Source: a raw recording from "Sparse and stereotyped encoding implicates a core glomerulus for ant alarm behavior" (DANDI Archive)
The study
The authors image odour-evoked calcium in the antennal lobe, the brain's first smell centre, of living clonal raider ants (Ooceraea biroi). They ask how alarm pheromones are represented across glomeruli, and how alike this is between individuals. Ants received alarm pheromones, general odorants or paraffin oil (negative control).

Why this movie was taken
It is one of many trials in the unilateral alarm pheromone set, and was not chosen for what it shows. A worker 91-98 days into adulthood (ObirOrco-QF2, 15xQUAS-GCaMP6s, ie1-DsRed) received 3% 4-methyl-3-heptanol from 2.3 to 7.3 s. GCaMP6s in olfactory sensory neuron axons brightens as calcium rises. Right antennal lobe, two-photon; up is lateral, right is anterior, though the picture may be rotated or mirrored. Left panel: fluorescence, dim planes brightened. Right panel: rise over the first two volumes, black 0% or less, white +150%; falls are not shown. Both are maximum projections of 8 of 33 planes (35-140 µm deep, 15 µm apart), so depth is lost. Sideways movement was corrected; depth drift or movement can still give speckle, patches or bright edges. 40 volumes, about 1.2 s apart, 0 to 47.18 s; 0.385 µm per pixel, each panel about 148 µm wide.

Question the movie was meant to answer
Does fluorescence in the antennal lobe change around the odour pulse and, if so, where, when and for how long?

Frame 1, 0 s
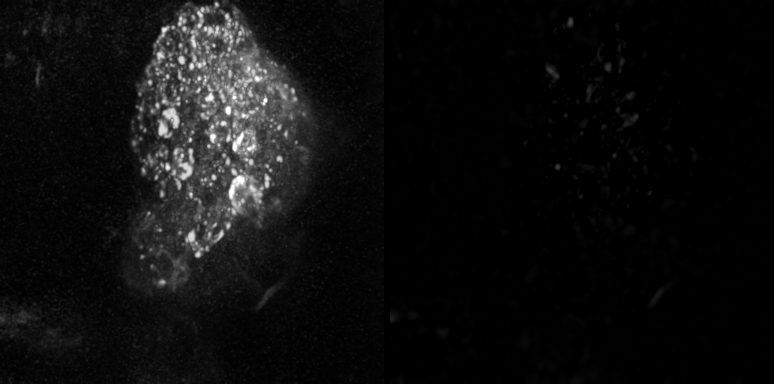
The olfactory sensory neurons of a clonal raider ant send their axons from the antenna into this antennal lobe, where they end in rounded knots of synapses called glomeruli. In insects generally, neurons sharing an odorant receptor converge on the same glomerulus, so an odour becomes a spatial pattern of active glomeruli; clonal raider ants have about 500. Odour opens receptor-Orco channels in the antenna, spikes travel inward, and calcium enters the axon terminals to trigger transmitter release. GCaMP6s reports that presynaptic calcium; the projection neurons and local interneurons that read and modify it are unlabelled. The experiment will ask which glomeruli respond to 4-methyl-3-heptanol, an alarm pheromone, and for how long.

The lobe is now at rest, 2.3 s before the odour. The axons fill it with uneven baseline fluorescence, dense in most of the lobe and fainter at one end, with bright puncta, clumps and partial rings. These probably reflect packed terminals, uneven sensor levels or sensor aggregates as well as resting calcium, so brightness here does not mean activity. The rise map holds only faint, scattered flecks and no coherent glomerulus-sized response. Because this volume is part of its own baseline, that map should be nearly dark, and the flecks are most simply noise or slight movement.

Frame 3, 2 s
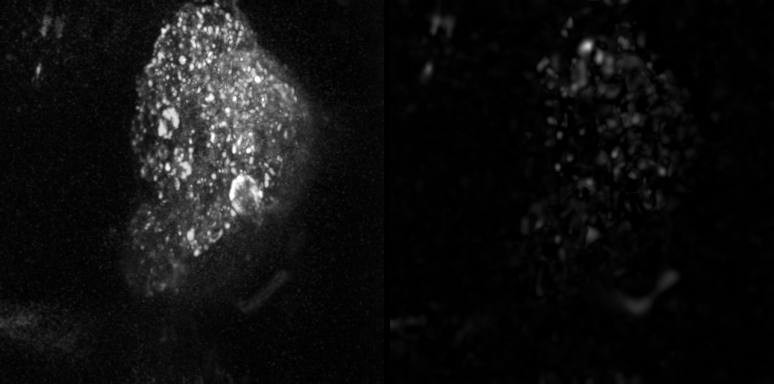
The lobe shows no clear odour response yet, although this volume, at about 2.4 s, falls almost exactly on odour onset. The pheromone must still reach the antenna and open receptor channels, and spikes must travel to the terminals before GCaMP6s brightens, so a strong signal would hardly be expected within about 0.1 s.

The rise map does change, with weak flecks across the whole lobe and a brighter spot near its lateral end, but they are mostly smaller than a glomerulus and do not fill a rounded unit. The tissue has probably shifted slightly in depth. Several clumps and partial rings of axon terminals have changed shape, and structures outside the lobe, including a curved strand beside it, have moved and give rises too. This is also the first volume outside the baseline, so more residual noise is expected. An early response in the brighter lateral spot cannot be excluded, but it would have to persist and spread through a glomerulus to be convincing.

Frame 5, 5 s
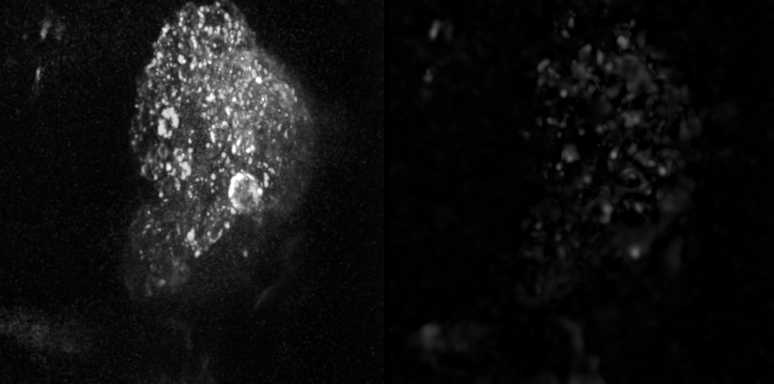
The sensory axons are now about 2.5 s past the nominal start of the pheromone pulse, and no glomerulus shows an unmistakable calcium rise. This is still early for these axons. In this ant's trial with the related alcohol 4-methyl-3-hexanol, the clearest glomerulus brightened only about 4 to 6 s after nominal onset, probably because odour takes time to reach the antenna and build up there. Absence now therefore says little about a response. The lateral bright spot faded by the next volume instead of spreading through a glomerulus, which argues against an early response there.

Tissue movement explains much of the change. The large ring of terminals looks more complete and is edged by thin arcs in the rise map, while the strand beyond the lobe has shrunk from view. A small spot appears beyond the lobe's dense edge, then its rise weakens; it is probably tissue shifting into a nearly dark region. Faint, smoother patches in the lateral lobe and along its dim margin approach glomerular size and could be weak responses, but similar rises outside the lobe make them unconvincing. Activity in the planes not shown would be missed.

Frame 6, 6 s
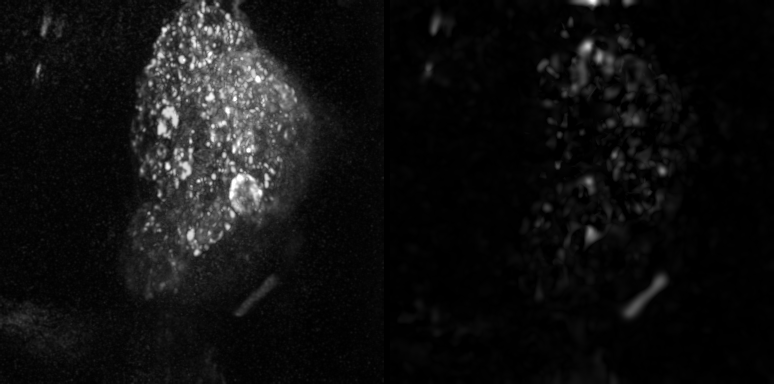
The pheromone pulse is nominally about 3.7 s old, and the sensory axons still show no sustained calcium rise filling a recognisable glomerulus. The strongest new rises are better explained by tissue shifting. A straight rod of tissue, perhaps an axon bundle or air tube, comes into view beyond the lobe's faint end, where only a trace lay before. The large ring of terminals now looks more like a filled disc, as expected if the optical section cuts that knot at another level. The very bright rise at the lobe's lateral tip lies against the image border, where tissue entering the field gives a false increase.

Just inside that tip, two or three patches brighten again. The brightest returns to about the level it had at 2 s, just as the pulse began, after nearly fading in between, so it probably moves in and out of the section. A soft patch in mid-lobe persists from the previous volume; it could be a weak response, but a lasting displacement would look the same. The small spot outside the dense edge has gone, which fits movement better than sustained activity.

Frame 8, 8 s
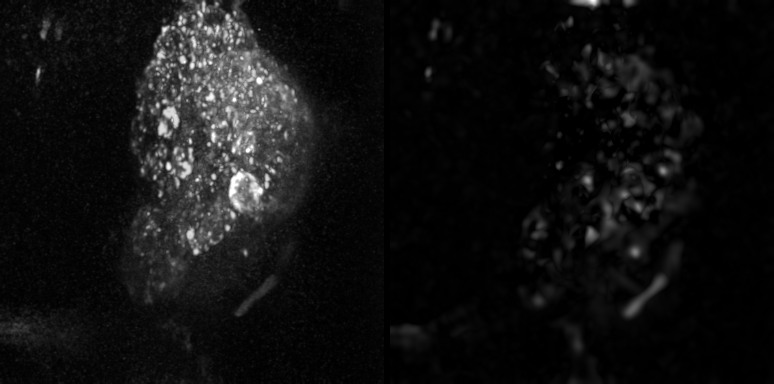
The pheromone pulse nominally ended at about 7.3 s, and the sensory axons now show two small rises at about the time a response would be expected. In this ant's trial with the related alcohol 4-methyl-3-hexanol, glomeruli brightened between about 6 and 8.5 s, so a start just after the nominal pulse can still be odour-evoked. Here a curved patch on the dim anterior margin jumps from about 11% to 26% in one volume. Over the lateral side of the large knot of terminals the average rise grows from about 7% to 20%, though still as broken arcs and fragments rather than a filled glomerulus. The patches just inside the lateral tip have faded instead.

Movement is also strong in this volume. The rod outside the lobe brightens, strands beyond the medial end strengthen, and the small spot outside the dense edge returns. A tilted or shifted section could therefore produce both new rises, and one volume cannot separate that from the first calcium entering active terminals. A response should persist while the structures outside the lobe come and go.

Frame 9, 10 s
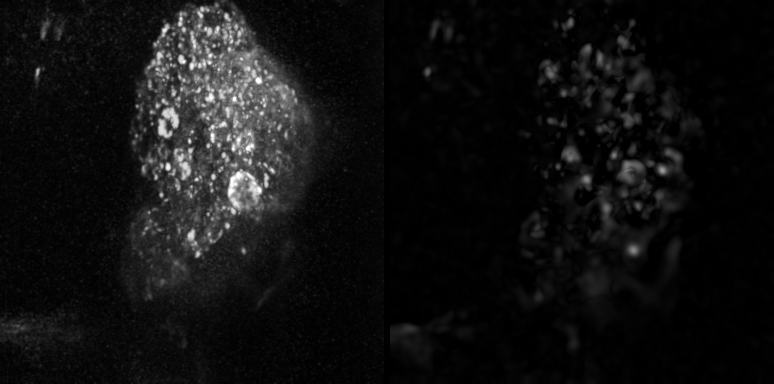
The sensory axons may now be starting to respond: a patch over the lateral side of the large knot of terminals doubles to about 40% and rounds up to glomerulus size, roughly 7 µm across. It is still crossed by a thin arc, so a shifted section remains possible. Its timing is that of an odour response in this preparation, however. The same group averages volumes 9 to 14 as the response peak (PMC11265976), and this is volume 9. The brightest part of the knot dims slightly meanwhile, so the patch may belong to a neighbouring, dimmer glomerulus at another depth.

The curved patch along the dim anterior margin holds at nearly 30%. In this ant's other 4-methyl-3-heptanol trial, a similar curved patch at nearly the same place relative to the knot brightened between about 7 and 8.5 s, which supports a weak evoked response there.

Elsewhere changes do not follow one time course. The rod beyond the faint end has almost vanished and the bright rise at the lateral tip is gone, while the small spot outside the dense edge has strengthened. These fit tissue moving through the imaged planes.

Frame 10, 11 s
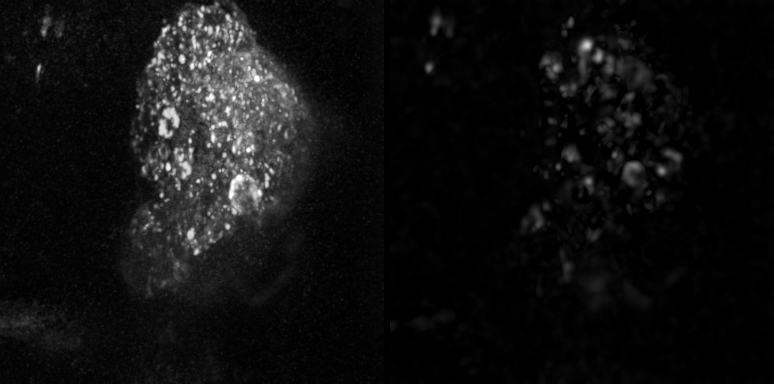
The sensory axons keep their best candidate response while the tissue around it changes. Beside the large knot of terminals, the patch has smoothed into a rounded rise about 7 µm across with a dimmer centre. It straddles the knot's lateral rim rather than filling the knot, so it probably reports a neighbouring or overlapping glomerulus at another depth. Its average rise is about 30%, a little lower than one volume ago. In this ant's trial with the related alcohol 4-methyl-3-hexanol, a patch of similar size, also with a dim notch, rose at 8.5 s on the same side of this knot. That makes odour-evoked calcium entry the likelier reading, although the knot has also changed shape, opening on its medial side.

The curved patch on the dim anterior margin also persists at nearly 30%, while most softer patches around it have faded and the small spot outside the dense edge has vanished again. Persistence through that shift favours calcium, but does not prove it. Near the lateral tip, two compact spots brighten again; the stronger one did so at 2 and 6 s, and its coming and going fits movement.

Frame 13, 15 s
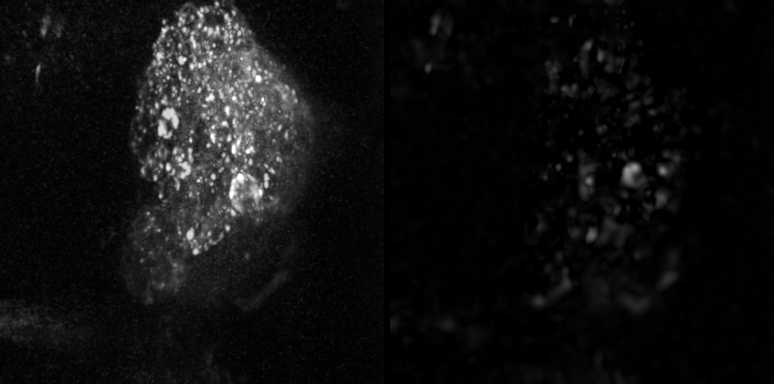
The sensory axons now show a sustained rise at one site, and odour-evoked calcium is its likelier cause. The rounded patch on the lateral rim of the large knot strengthened to nearly 50% in the next volume, then held near 45% with a dimmer notch, while most lateral rises faded. It began just after the nominal pulse, as responses in this ant's 4-methyl-3-hexanol trial did. Lack of decay by 15 s is not unusual either: the strongest glomerulus in that trial was still above three-quarters of its peak at this point. Lingering odour and continued firing could keep calcium high. A lasting shift of this bright knot could add to the rise.

Along the dim anterior margin, the curved patch has fallen by half over two volumes, from about 32% to 15%, while its neighbouring spot persists. That spot was already bright at 4 s, before any likely response, so the two need not share a cause.

The lateral spots fade as a curved strand outside the lobe sharpens and brightens, along with tissue around the lobe's faint end. This opposite change most simply means that the tissue has tilted or shifted in depth again.

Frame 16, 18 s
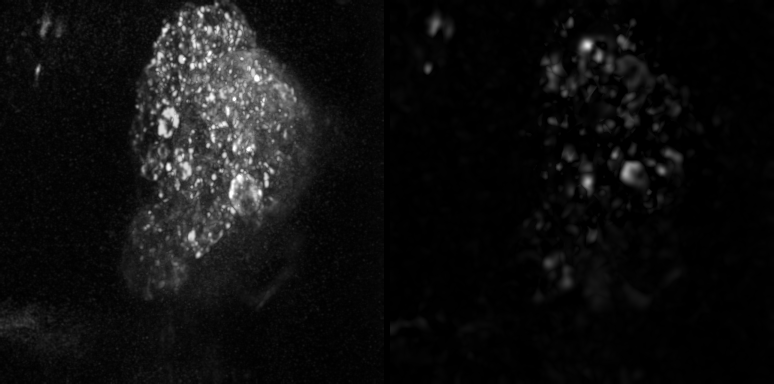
The sensory axons keep one steady rise, about 11 s past the nominal pulse, while much else flickers with tissue movement. The rounded patch on the large knot's lateral rim stands near 50%, slightly higher than at 15 s, and keeps its dimmer notch while structures around it reverse within a volume. Continued firing, with calcium staying high in one set of terminals, is a good explanation. The slow climb is unlike this ant's 4-methyl-3-hexanol trial, where the strongest glomerulus peaked by about 10 s, so some displacement may be adding to it. The curved patch on the anterior margin has recovered to about 26%.

Near the lateral tip, spots and a broad, faint crescent brighten, mostly weaken one volume later, then return. The rod beyond the faint end flares and fades, and the small spot outside the dense edge lasts a single volume. Rapid reversals in tissue and near-dark surroundings suggest repeated shifts in depth, perhaps from haemolymph pumping or muscle activity. A compact spot posterior to the large knot doubles to about 70% at 17 s and stays high; it is smaller than a glomerulus, so its cause is unclear.

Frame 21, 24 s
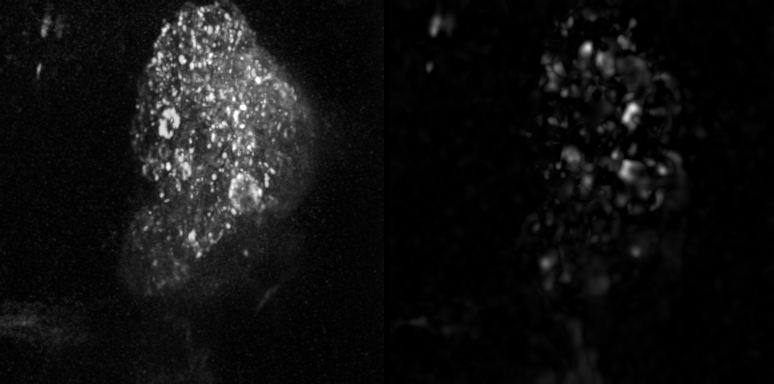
The sensory axons, now about 17 s past the nominal pulse, show one new rise that is probably too late to be evoked by the odour. A hook-shaped patch in mid-lobe, close to glomerular size, jumps from about 20% to 45% one volume before this one and now reaches 73%. A bright, partly ring-shaped cluster of terminals emerges at the same place. Spontaneous firing in one glomerulus could do this, and the ring does not count against it: in this ant's 4-methyl-3-hexanol trial, the strongest responding glomerulus lit up as a ring of puncta. A knot sliding into the section would look similar.

The rounded patch on the large knot's rim climbed to about 60%, dipped for a single volume, recovered and now reads just above 50%. At the dip, tissue beyond the lobe's medial end flares, and a spot near the rod disappears, then returns. The rod itself alternates between curved and straight outlines. This shared, reversible jolt shows that movement modulates the patch. It does not show that movement made it, because calcium-bright terminals would also dim when carried out of the section.

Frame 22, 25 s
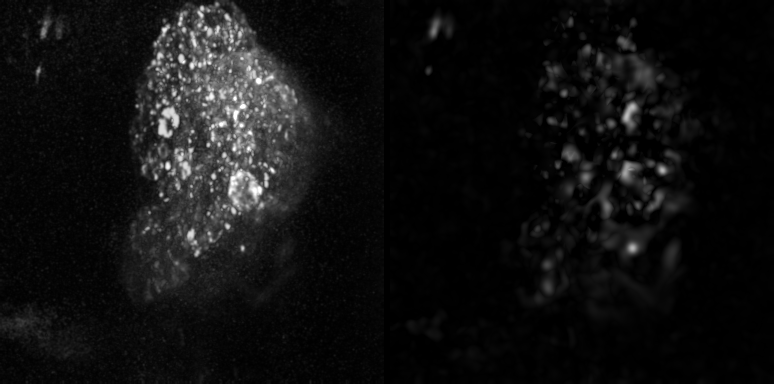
The sensory axons, now about 18 s past the nominal pulse, give no new glomerulus-filling calcium rise; within one volume the tissue has probably lurched in depth again. The rod beyond the faint end almost vanishes from the fluorescence and the tissue past the medial end darkens, while the small spot outside the dense edge brightens and shifts slightly. Patches near the lateral tip fade as a broad, hazy rise strengthens beside them. Next to the large knot of terminals, a forked, strand-like rise appears; that shape suits an axon bundle or the borders between glomeruli entering the section better than one active glomerulus.

The mid-lobe hook weakens from about 73% to 62% but keeps its shape, as calcium clearing from one glomerulus after spontaneous firing could do. The notched patch on the large knot's rim holds near 50%. Both persist through a change that strongly alters structures outside the lobe, so neither simply follows the depth. A fixed, rim-like outline cannot decide between calcium and displacement, because terminals in these glomeruli are already arranged in rings.

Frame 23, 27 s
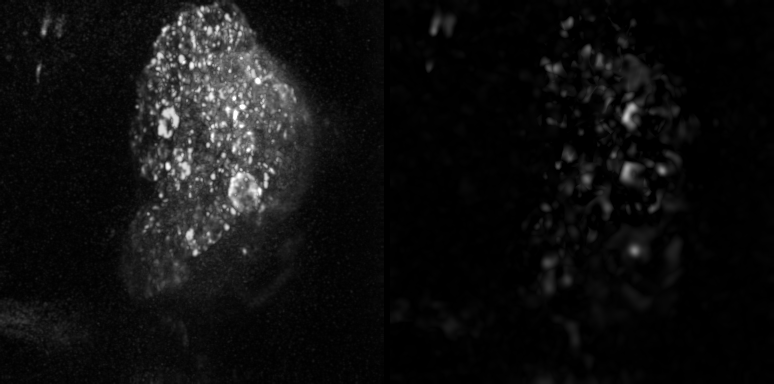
The sensory axons, now about 19 s past the nominal pulse, show no new glomerulus-filling calcium rise, and their two lasting rises are both lower. The mid-lobe hook has slipped to about 58% from 73% at 24 s, with the same curved outline. On the large knot's lateral rim, the patch falls from about 51% to 43% and becomes a smoother, squarer bracket around a dark centre. Slow loss of calcium from terminals could do both; this ant's strongest glomerulus in the 4-methyl-3-hexanol trial also faded over more than 10 s. A changing section may contribute, especially to the bracket's new shape.

Much of the last volume's other change reverses. The broad haze near the lateral tip and the forked strand beside the large knot both weaken. The strand beyond the lobe's medial end sharpens again and a trace of the rod returns past the faint end. Recovery of such separate structures within one volume suggests that the tissue is partly settling back after a shift in depth, rather than many glomeruli changing their firing together.

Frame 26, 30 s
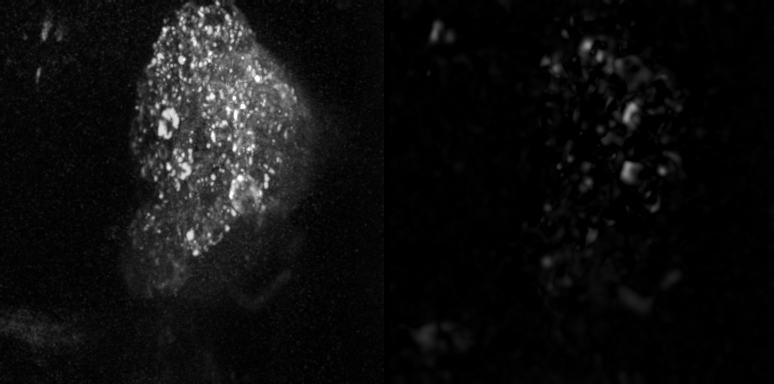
The sensory axons, now nearly 23 s past the nominal pulse, show no new calcium rise filling a glomerulus, while the tissue slips again between about 28 and 29 s. In that one volume the small spot outside the dense edge vanishes and the strand beyond the lobe's medial end fades. The rod past the faint end then thickens and bends into a hook, and hazy tissue farther out brightens by 30 s. Opposite changes in structures outside the lobe point to a new depth or tilt, not to fresh firing.

The mid-lobe hook holds near 60% through this slip, then falls to about 48% at 30 s, a third below its level at 24 s. The bracket on the large knot's rim has eased to about 36%, from around 60% at 23 s, and the curved patch on the anterior margin has fallen to about 12%. Gradual falls that ignore an abrupt slip fit slowly clearing calcium better than a fixed displacement, although bleaching or slow drift could contribute. Two spots near the lateral tip strengthen until 29 s and then weaken, probably passing through the section.

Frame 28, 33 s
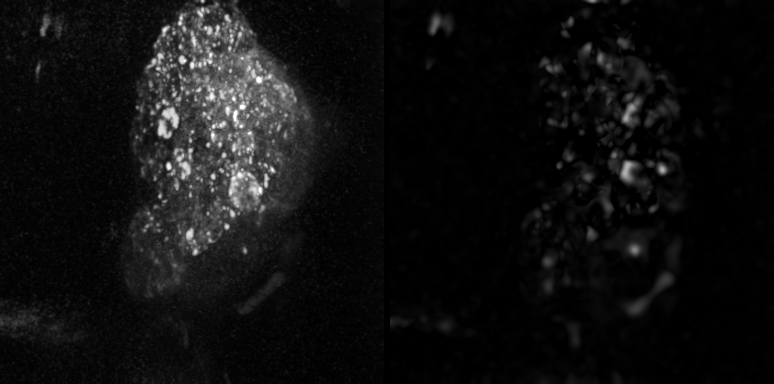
The sensory axons, now about 25 s past the nominal pulse, still show no new calcium rise filling a glomerulus. The tissue has instead probably moved to another depth or tilt. The rod beyond the lobe's faint end straightens from a hook within one volume and then holds, while the small spot outside the dense edge returns and strengthens over two. A forked strand beside the large knot of terminals also reappears. The spot and strand rose together at about 25 s, which suggests the same level has come back into the section, though the rod was then almost gone, so the lobe has not simply returned to one position.

The bracket on the knot's rim dips to about 27% at 31 s and rebounds to about 53%, broader, as the knot itself looks more filled. Such a swing within one volume follows the movement, whether or not calcium is also raised there. The mid-lobe hook becomes more broken but continues its slow decline, now near 47%, as calcium clearing after spontaneous firing could. A compact spot between knot and margin brightens, then eases slightly; it has been bright since 4 s and is smaller than a glomerulus.

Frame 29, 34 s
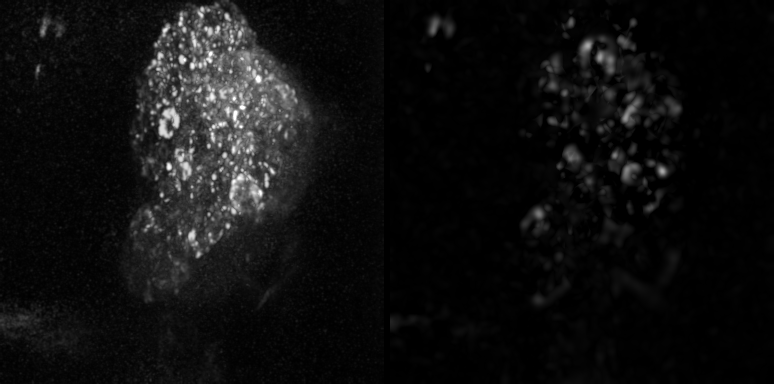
The sensory axons, now nearly 27 s past the nominal pulse, show several new rises at once, but the tissue has slipped in depth in the same volume. Outside the lobe, the rod thins to a faint line and the small spot vanishes, while the forked strand beside the large knot fades.

Rises appear or strengthen together at separate sites: a rounded patch posterior to the knot, where a cluster of terminals now looks more ring-like; a curved patch where the dense lobe meets its faint medial end, with terminals coming into view; and arcs near the lateral tip. Spontaneous firing in several glomeruli could do this, but the shared timing and newly visible structure fit different knots entering the section better. The posterior patch also rose at 10 and 24 s, when the rod was likewise thin or faint, which points to a recurring depth.

The bracket on the large knot dims to about 35% and curls into a partial ring around a darker centre, as a shifting section would explain. The mid-lobe hook is near 42%, little more than half its level at 24 s, and continues its slow decline.

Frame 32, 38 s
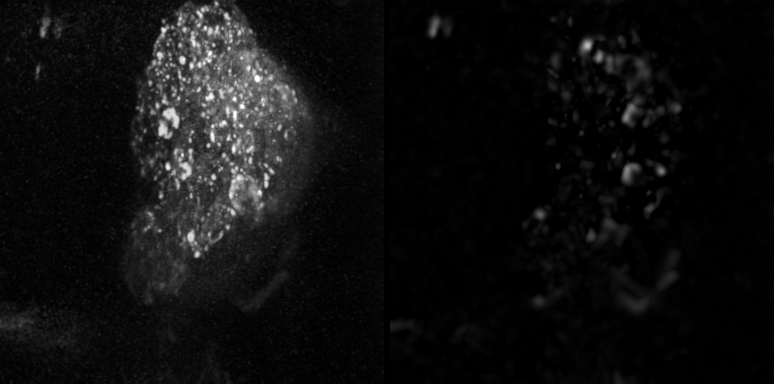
The sensory axons, now about 30 s past the nominal pulse, lose two of the recent rises, and no new one fills a glomerulus. The rounded patch posterior to the large knot holds for one volume, then fades over the next two as its ring-like cluster of terminals closes up. The curved patch at the faint medial end shrinks gradually to a spot. Such fades could be GCaMP6s decaying after spontaneous firing, but the posterior patch has risen several times when the rod outside the lobe thinned, so movement is the better explanation there.

The tissue clearly shifts in the last volume: the rod broadens into a bright hook beyond the faint end, a curved row of terminals emerges at the dense lobe's medial edge, and a spot near the lateral tip rebounds after dimming. A hazy, incomplete ring beside that tip grows, then eases. The mid-lobe hook wavers and ends near 37%, about half its level at 24 s. The large knot's bracket opens, then rounds up again, with its rise between about 30% and 40%; movement reshapes it on top of a slow fall.

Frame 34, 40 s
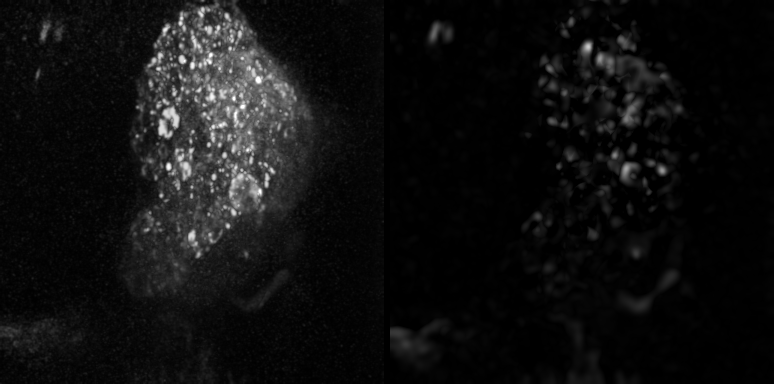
The sensory axons, now about 32 s past the nominal pulse, show one brief rise that nearly fills a rounded patch, but it is much too late to be tied to the odour. It appears within one volume at the cluster of terminals posterior to the large knot, where a patch rose at 34 s, and has halved by 40 s. A short burst of spontaneous firing could do this. However, the rod beyond the faint end dims and recovers over the same two volumes, a pairing seen at earlier rises here, so a passing shift in depth is likelier.

By 40 s many rises smaller than a glomerulus have spread across the lobe, especially its posterior side, while the small spot outside the dense edge returns and the strand beyond the medial end brightens. Such widespread speckle fits displaced puncta better than glomeruli firing together. The mid-lobe hook breaks up further and stays near 40%. The large knot's bracket narrows and curls around its dark centre, though its average rise is slightly higher, as a shifted rim would give. The haze near the lateral tip spreads into a broad band without resolving into a glomerulus.

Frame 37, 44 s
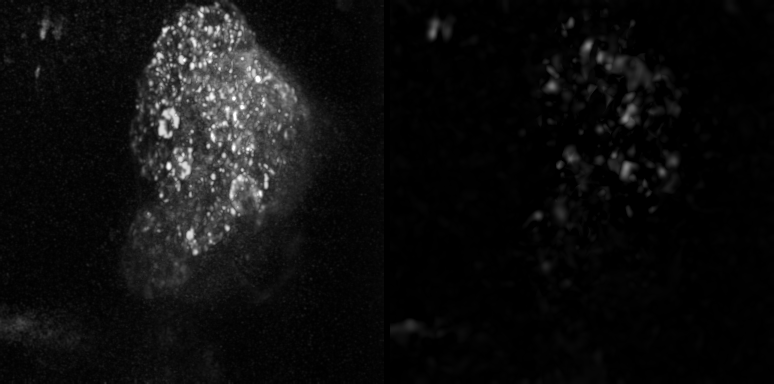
The sensory axons, now about 36 s past the nominal pulse, give no new calcium rise filling a glomerulus, and many of the small rises seen at 40 s thin out as the tissue moves again. The rod beyond the faint end straightens and brightens at 41 s, returns to a dim hook one volume later, then almost vanishes by 44 s. The strand beyond the medial end fades too, and a flare at the lateral tip's image border lasts a single volume. Fading inside and outside the lobe together fits a new depth better than many glomeruli falling silent.

The bracket on the large knot of terminals has fallen to about 28%, less than half its highest level. Slow clearing of calcium could explain that long decline, with movement causing its sudden dips. The mid-lobe hook is near 33%, also less than half its level at 24 s, which argues against a fixed displacement. The compact spot anterior to the knot drops abruptly at 44 s, more like the shift. A patch at the dense lobe's posterior-medial edge strengthens at 42 s, then shrinks, while the lateral haze persists.

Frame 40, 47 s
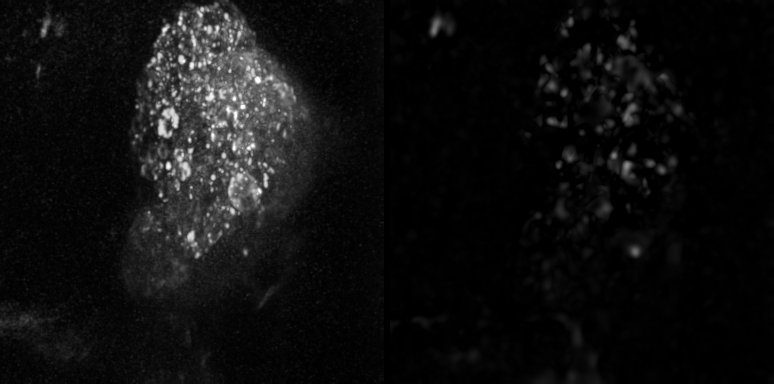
The sensory axons, now about 40 s past the nominal pulse, end the recording with little left of the rise that best fitted an odour response. The bracket on the large knot's rim, near 60% at 23 s, narrows to about 15% at 45 s, then rebounds to about 27% as the tissue shifts. A slow fall in calcium with movement on top would give this course. The mid-lobe hook has also declined, from about 73% at 24 s to 31%. It remains visible but began too late for the pulse, so spontaneous firing or an entering knot could explain it.

The tissue is still moving: the rod beyond the faint end returns faintly at 45 s, flares straight and bright at 46 s alongside a flash at the lateral tip's image border, then dims at 47 s. In that last volume the small spot outside the dense edge and the medial strand reappear, and small rises spread across the lobe. Much the same was seen at 40 s, so the lobe is probably revisiting similar depths. A soft patch posterior-medial to the knot appears only at the end. Responses in the 25 planes not shown would be missed.

